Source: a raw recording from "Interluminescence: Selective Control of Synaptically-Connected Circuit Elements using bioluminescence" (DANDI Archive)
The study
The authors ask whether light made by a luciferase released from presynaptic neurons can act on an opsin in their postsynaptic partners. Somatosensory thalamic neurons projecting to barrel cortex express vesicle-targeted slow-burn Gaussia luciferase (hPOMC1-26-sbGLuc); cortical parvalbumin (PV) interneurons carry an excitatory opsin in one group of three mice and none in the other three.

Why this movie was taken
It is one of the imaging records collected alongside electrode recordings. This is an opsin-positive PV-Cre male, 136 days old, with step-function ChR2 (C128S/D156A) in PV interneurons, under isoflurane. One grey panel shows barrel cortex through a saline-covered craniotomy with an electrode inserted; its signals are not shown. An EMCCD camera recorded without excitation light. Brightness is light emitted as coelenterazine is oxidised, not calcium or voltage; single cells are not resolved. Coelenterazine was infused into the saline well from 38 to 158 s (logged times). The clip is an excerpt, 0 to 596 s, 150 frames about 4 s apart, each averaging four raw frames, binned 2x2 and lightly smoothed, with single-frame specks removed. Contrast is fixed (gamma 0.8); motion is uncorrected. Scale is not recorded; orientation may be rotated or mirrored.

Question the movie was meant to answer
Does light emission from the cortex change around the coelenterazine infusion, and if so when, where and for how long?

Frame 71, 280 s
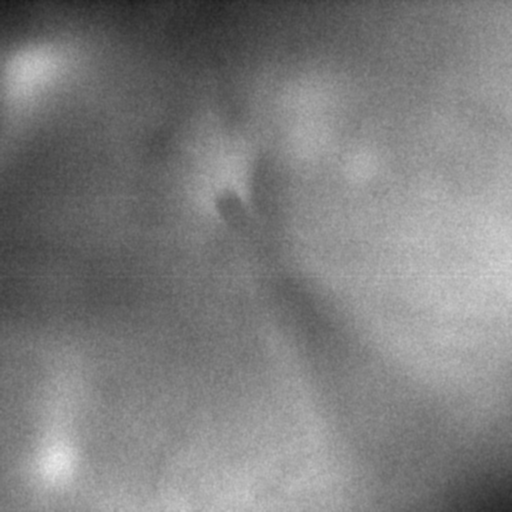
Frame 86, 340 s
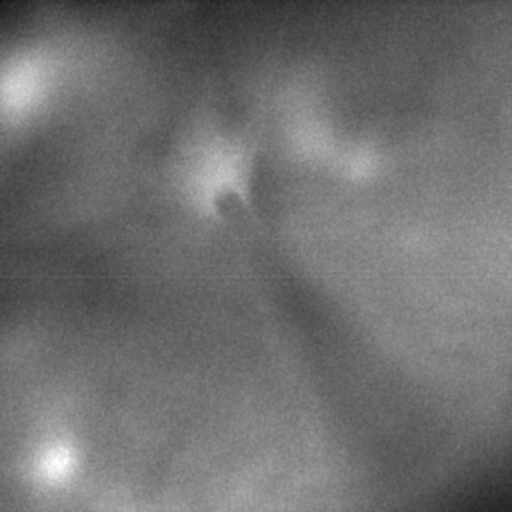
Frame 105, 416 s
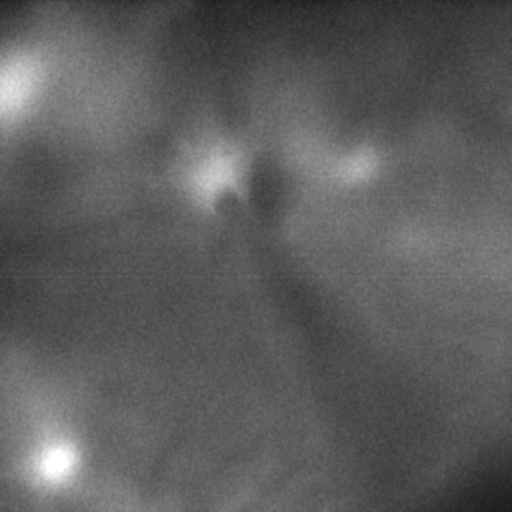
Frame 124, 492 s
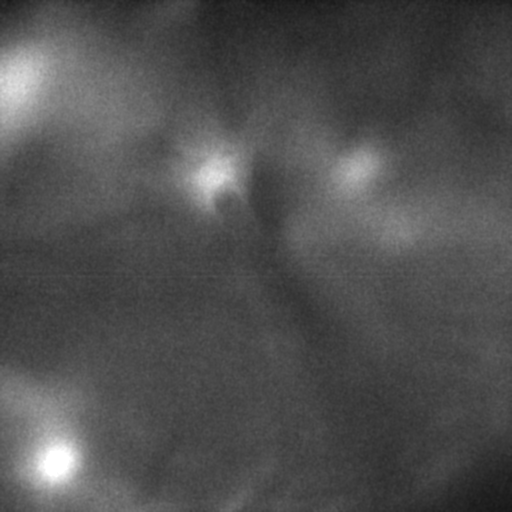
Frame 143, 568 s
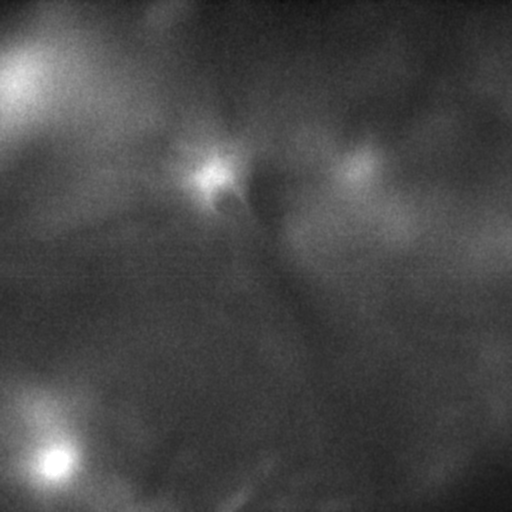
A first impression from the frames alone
The entry-point patch brightens and sharpens into a core with radial spokes while the shared glow fades. Seen: between 280 and 596 s a broad soft patch becomes a brighter, tighter core in the same place. From about 424 s short, fine rays and dark gaps surround it, while the haze around it falls. A blob of dissolving fluid should blur and weaken. Inference: sbGLuc is fixed in, or slowly leaking from, cortex injured or dimpled by the electrode. The spokes may be small vessels, tissue folds or tears, or axon bundles. If so, light at the recording site differs from the field mean in both size and timing, and any PV opsin response recorded there would be driven by a local and possibly injury-made source. The notes describe the gain but not the radial texture or the sharpening.

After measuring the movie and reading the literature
Light at the electrode tip outlasts surrounding glow
After the light-making chemical was added over one mouse's brain, a small patch at the presumed electrode entry kept brightening and became more compact for about five minutes while most of the surrounding glow faded; three of four other mice had an unusually lasting patch near the electrode, but none had the continued brightening or narrowing, and the cause is untested.

The cause cannot be tested here: there is no luciferase-free mouse, moved probe, vessel image or track histology. What can be measured is where light lasts.

Coelenterazine first lights the fluid, then the tissue. In this mouse, from 280 to 596 s, the patch beside the dark tip, presumed to be the electrode entry, rose from about 855 to 1123 units while the whole field fell from 771 to 621. The size of the rise depends on where one measures: +237 at the late peak, +106 at the early peak, 15 px away. It is positive at each, while only a tenth of the field brightened. The clip ends before any peak.

The patch also became more compact, its half-width falling from 36 to about 20 px. Light added in each interval after 340 s kept a half-width of 15-17 px while the skirt dimmed. A small stationary source growing inside a fading broad one explains this better than a contracting blob. The overlying glow probably contributes to both the sharpening and the emergence of detail, because the camera projects all depths onto one plane. The dark tip's edge did not sharpen.

The "spokes" are reproducible, almost identical in odd and even frames, unlike two control places. They are not clearly rays: inner and outer bands barely agree, and the strongest features flank the probe. Another bright spot also has fixed structure, and optical flare is not fully excluded. Fixed short lobes is as far as the data go.

In 3 of 4 other movies the place near the probe is unusually persistent compared with the whole field (93rd to 99th percentile); in the fourth it is ordinary (74th). In none does it keep rising, and in none does it narrow. Bright lasting patches also lie elsewhere, many along what look like cut margins. Access or leak at disturbed tissue would explain both, but so would dense luciferase axons at the targeted site. Luciferase-free light is possible through superoxide (PMC4709142); native coelenterazine did not react with tested serum proteins (PMC10346935).

The source paper averaged light in a circle directly beside the electrode and plots group means in Fig. 7b, with opsin-negative controls. The local time course is thus partly published. The spatial comparison was not found in the text read. Its use is modest: light at the probe may not stand for light elsewhere. Whether it drives the recorded neurons is untested.

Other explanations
1. Pure unmasking, source unchanged. Against: absolute gain of 100-240 units while the field falls. It explains the other movies, whose cores dim (late/mid 0.57-0.97). About 15% here.
2. Dense sbGLuc axons at the targeted site, not injury. For: the probe was aimed at the expressing cortex, and several lasting patches lie away from it. Against: the patch hugs the probe tip. About 20%.
3. Luciferase-free coelenterazine light from damaged tissue or blood. Native coelenterazine did not react with the serum proteins tested, including human and bovine albumin (PMC10346935); cell superoxide does make it glow, more weakly than luciferase (PMC4709142). About 10%.
4. Fluid held against the shank. For: the fitted peak moved about 16 px and the early-peak centre gains less. Against: the late pattern is fixed for minutes and the added light does not spread. About 10%.
5. Refocus or drift. Static-region shift about 2 px from frame 71 and under 0.6 px after frame 111; the tip's 20-80% edge went from about 10 to 12 px, not sharper. About 5%.
6. Spokes as flare. Match with the lower-left spot depends on its chosen centre: r=0.14 (38% of rotations do as well), -0.17 to 0.53 over nearby centres, 0.58 at another centre. Not supported, not excluded. Noise and row banding are excluded. Vessels, folds, tears and shadows cannot be told apart.
Percentages overlap with the best explanation and are judgments.

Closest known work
Nearest: PMC8752598 (opened), the same experiment; it averages light beside the electrode over time. Left as new: the comparison of that place with the field, its persistence in 3 of 4 other movies, and, in one animal only, absolute gain, narrowing and fixed outline.
PMC4709142 (opened, passages): coelenterazine glows with cellular superoxide without luciferase; same substrate, but no electrode or cortex in the passages read.
PMC10346935 (opened, passages): native coelenterazine non-reactive with tested serum proteins; in vitro.
PMC12175009 (opened, one passage): luminopsin light through thinned skull; no probe-site patch in that passage.
PMC11217463 (not opened; abstract opening): cortical electrode implantation opens the blood-brain barrier; no luciferin mentioned.
PMC11213259 (not opened): bioluminescent optogenetics in choroid plexus.

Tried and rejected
Noise as the spokes: rejected. Row banding: rejected, pattern r=0.999 after removal. Shared flare with the lower-left spot: unstable result, not excluded. Refocus: no support. Core saturation: none. True radial rays: not supported. Same rise or narrowing in other animals: 0 of 4. My first statement that all four others repeat was too wide: against a whole-field comparison it is 3 of 4. First half-widths in other movies used hand-guided centres; in 2485 the true late maximum was about 11 px away.
Could processing have made it? Averaging four frames, 2x2 binning, 1 px smoothing and speck removal cannot make a gain of 100+ units over minutes or a 16 px narrowing, and fixed contrast excludes auto-scaling. The excerpt does limit the result: the clip stops at 596 s, before any peak, and raw frames continue. Projection of depth onto one plane with glowing fluid above can and probably does produce part of the sharpening and the appearance of lobes. Searches found no printed probe-site glow, limited to open PMC abstracts.

